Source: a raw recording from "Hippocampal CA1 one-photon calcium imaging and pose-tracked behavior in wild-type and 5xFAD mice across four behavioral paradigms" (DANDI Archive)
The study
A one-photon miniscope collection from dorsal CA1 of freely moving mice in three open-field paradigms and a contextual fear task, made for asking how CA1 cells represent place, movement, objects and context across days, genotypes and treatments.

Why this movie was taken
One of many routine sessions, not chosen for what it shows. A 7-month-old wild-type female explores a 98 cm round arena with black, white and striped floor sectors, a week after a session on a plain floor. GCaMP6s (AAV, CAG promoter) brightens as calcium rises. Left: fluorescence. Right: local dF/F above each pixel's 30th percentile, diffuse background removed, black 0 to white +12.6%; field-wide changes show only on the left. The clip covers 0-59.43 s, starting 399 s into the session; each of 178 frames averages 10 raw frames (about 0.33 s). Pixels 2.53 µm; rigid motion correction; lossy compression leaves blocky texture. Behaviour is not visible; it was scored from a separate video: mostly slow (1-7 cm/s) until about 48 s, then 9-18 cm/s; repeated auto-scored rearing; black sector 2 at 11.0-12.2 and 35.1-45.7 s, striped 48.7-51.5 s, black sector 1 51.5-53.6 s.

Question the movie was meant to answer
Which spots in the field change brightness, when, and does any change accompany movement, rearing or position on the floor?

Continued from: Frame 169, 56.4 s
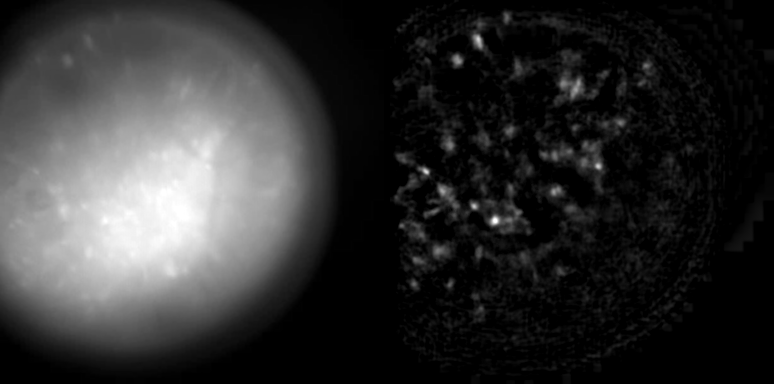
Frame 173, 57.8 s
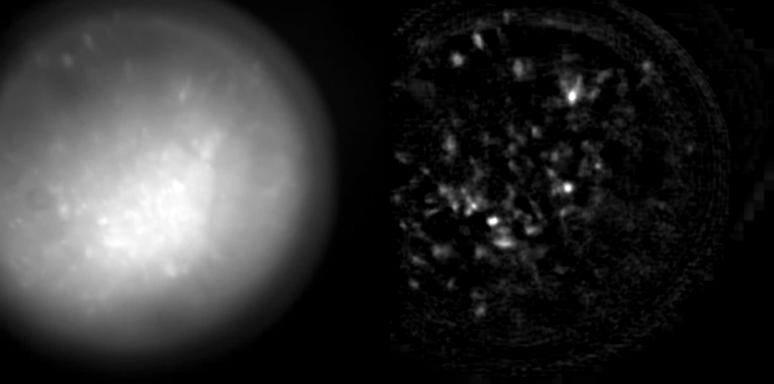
CA1 recruits two well-separated cells almost together while the lower-belt burst continues. One soma above the belt emerges by 57.1 s at the end of a diffuse patch left by the cell that peaked there near 53.7 s, and strengthens to 57.8 s. A belt cell appears beside a fainter cluster by 57.1 s and is strong by 57.4 s. These climbs over roughly 0.3-1 s suggest several spikes loading GCaMP6s. The forked glow above the first soma may be its processes, but because it was lit before the soma, the earlier active neighbour or neuropil fits as well.

The stronger lower-belt soma brightens further and broadens by 57.8 s, perhaps as a touching neighbour joins. Its weaker companion peaks around 56.7-57.1 s, then dims, while a blurred patch beneath grows, probably out-of-focus cells. A cell toward the side also fades.

The raw glow falls about 3% from 56.7 to 57.8 s, and the elongated one of two distant spots farther above the belt loses about a fifth of its signal, so the view is not perfectly steady. The two new somata brighten against that fall, which favours real bursts. The mouse is still running along the wall outside the scored sectors, and auto-scored rearing starts only at 57.5 s, after both onsets. Changing position or shared network input could align them; so could chance.

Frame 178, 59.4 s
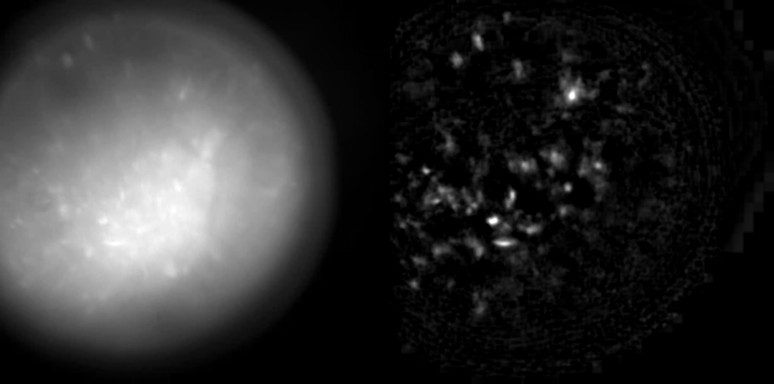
CA1 ends the clip with the same staggered turnover: one recent burst clears while neighbouring cells start. The belt cell that switched on near 57.4 s dims steadily to 59.4 s, whereas the soma above the belt that rose alongside it stays strong, so their near-shared onset did not mean equal firing. A slender belt cell between the fading cell and the lower-belt soma emerges at 58.1 s, peaks around 58.4-59.1 s and then weakens, like a brief burst. A small spot toward the side follows at 58.8 s; it is the side cell that was bright at 55.7 s, firing again.

The blurred patch beneath the lower-belt soma sharpens and holds, so it is better read as one elongated cell or adjoining cells than as only out-of-focus glow. Diffuse patches in the upper belt grow from 58.8 s, probably deeper cells or neuropil.

Across the minute, single cells turn over during both slow and faster movement, and inside and outside auto-scored rearing at about the same rate. Floor and place tuning stay unresolved because most sectors were crossed once. The focal plane also drifted after about 34 s, so part of the difference between the early and late active sets is in what could be seen rather than in who fired.

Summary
Dorsal CA1 represents experience through sparse, changing sets of active cells. Spike bursts let calcium in, and GCaMP6s brightens quickly and fades over seconds, so each frame overlays present and recent firing. Here, individual cells turned over throughout the minute. One belt cell stayed bright from about 6 to beyond 12.4 s, probably through repeated firing. More clustered recruitment came at 13.1-14.1 and 17.8-18.5 s. From 19.8 s, with a near-joint step at 20.8-21.5 s, strong bursts built a compact active group, clear at 28.9 s, which waned by 34.2 s.

A scattered set rose at 34.6-36.3 s, followed by upper-edge and lower-belt bursts to 40.6 s. A group off the belt's side rose at 46.3-47.3 s, and most of it dimmed by 51.0 s as other cells took over. Turnover continued during running to 59.4 s. Several cells fired more than once, seconds to tens of seconds apart. From about 34 s the field-wide glow climbed and the focal plane drifted, so late and early sets are not sampled equally.

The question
Partly answered. Which spots change, and when, is clear. Single-cell onsets were about as frequent inside auto-scored rearing (2.1 per second) as outside (2.2), and no more frequent during running (1.8) than before it (2.2), although later blur may hide some. What does accompany movement is the field-wide glow: averaged in 2 s steps it follows speed (correlation 0.78, or 0.51 with the linear trend removed), and does so in two other wild-type recordings (0.51 and 0.65). It may be neuropil activity, blood flow or optics.

No floor effect is established. One of the off-belt pair lit near the first black sector 2 visit had already flared at 9.1-9.7 s, the pair did not clearly return during 35.1-45.7 s, and the first rises at 34.6-35.3 s were too early for entry to cause them. The striped floor and black sector 1 were crossed once each. The step at 20.8-21.5 s coincides with reaching the wall and a scored rearing onset, and the side group at 46.3-47.3 s with rearing at the wall, but each is one occasion. Place remains untested without a path.

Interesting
1. Nearby cells tend to burst in turn: the side pair at 19.8-24.5 s, the upper-edge pair at 25.9-28.9 s and the upper-edge group at 36.9-39.3 s. Among spots within 30 µm, 19% of onset pairs fell within 3 s, against about 10% when cell positions were shuffled. Shared input could do this, but so could light spilling between neighbours, and two-photon work in freely moving mice found no similarity of place fields among nearest neighbours (PMC12933062). Fairly sure of the excess, unsure of the cause. Test: demix cells across the session and repeat the shuffle.

2. Separated cells rose within a second at 17.8-18.5, 20.8-21.5 and 34.9-35.6 s. The fullest second held six detected onsets, which independently shifted cells matched or exceeded in most shuffles, so chance suffices and no network burst is shown; eight cells starting in one frame would have stood out. A small ripple-linked event cannot be excluded. Test: more minutes at the raw frame rate, with field recordings.

3. The glow stays within about 10% until 33 s, then climbs to roughly 12% above its early level, starting as the mouse begins to move and before it runs fast. A steady bright spot beside the belt widens over the same time from about 16 to 23 µm, while distant spots above the belt brighten. Brain movement under the lens, shifting the focal plane, fits all three; blood flow or neuropil could add to the glow. Fairly sure of a focus change, unsure what drives it. Test: a calcium-independent channel, compared with speed and head acceleration.

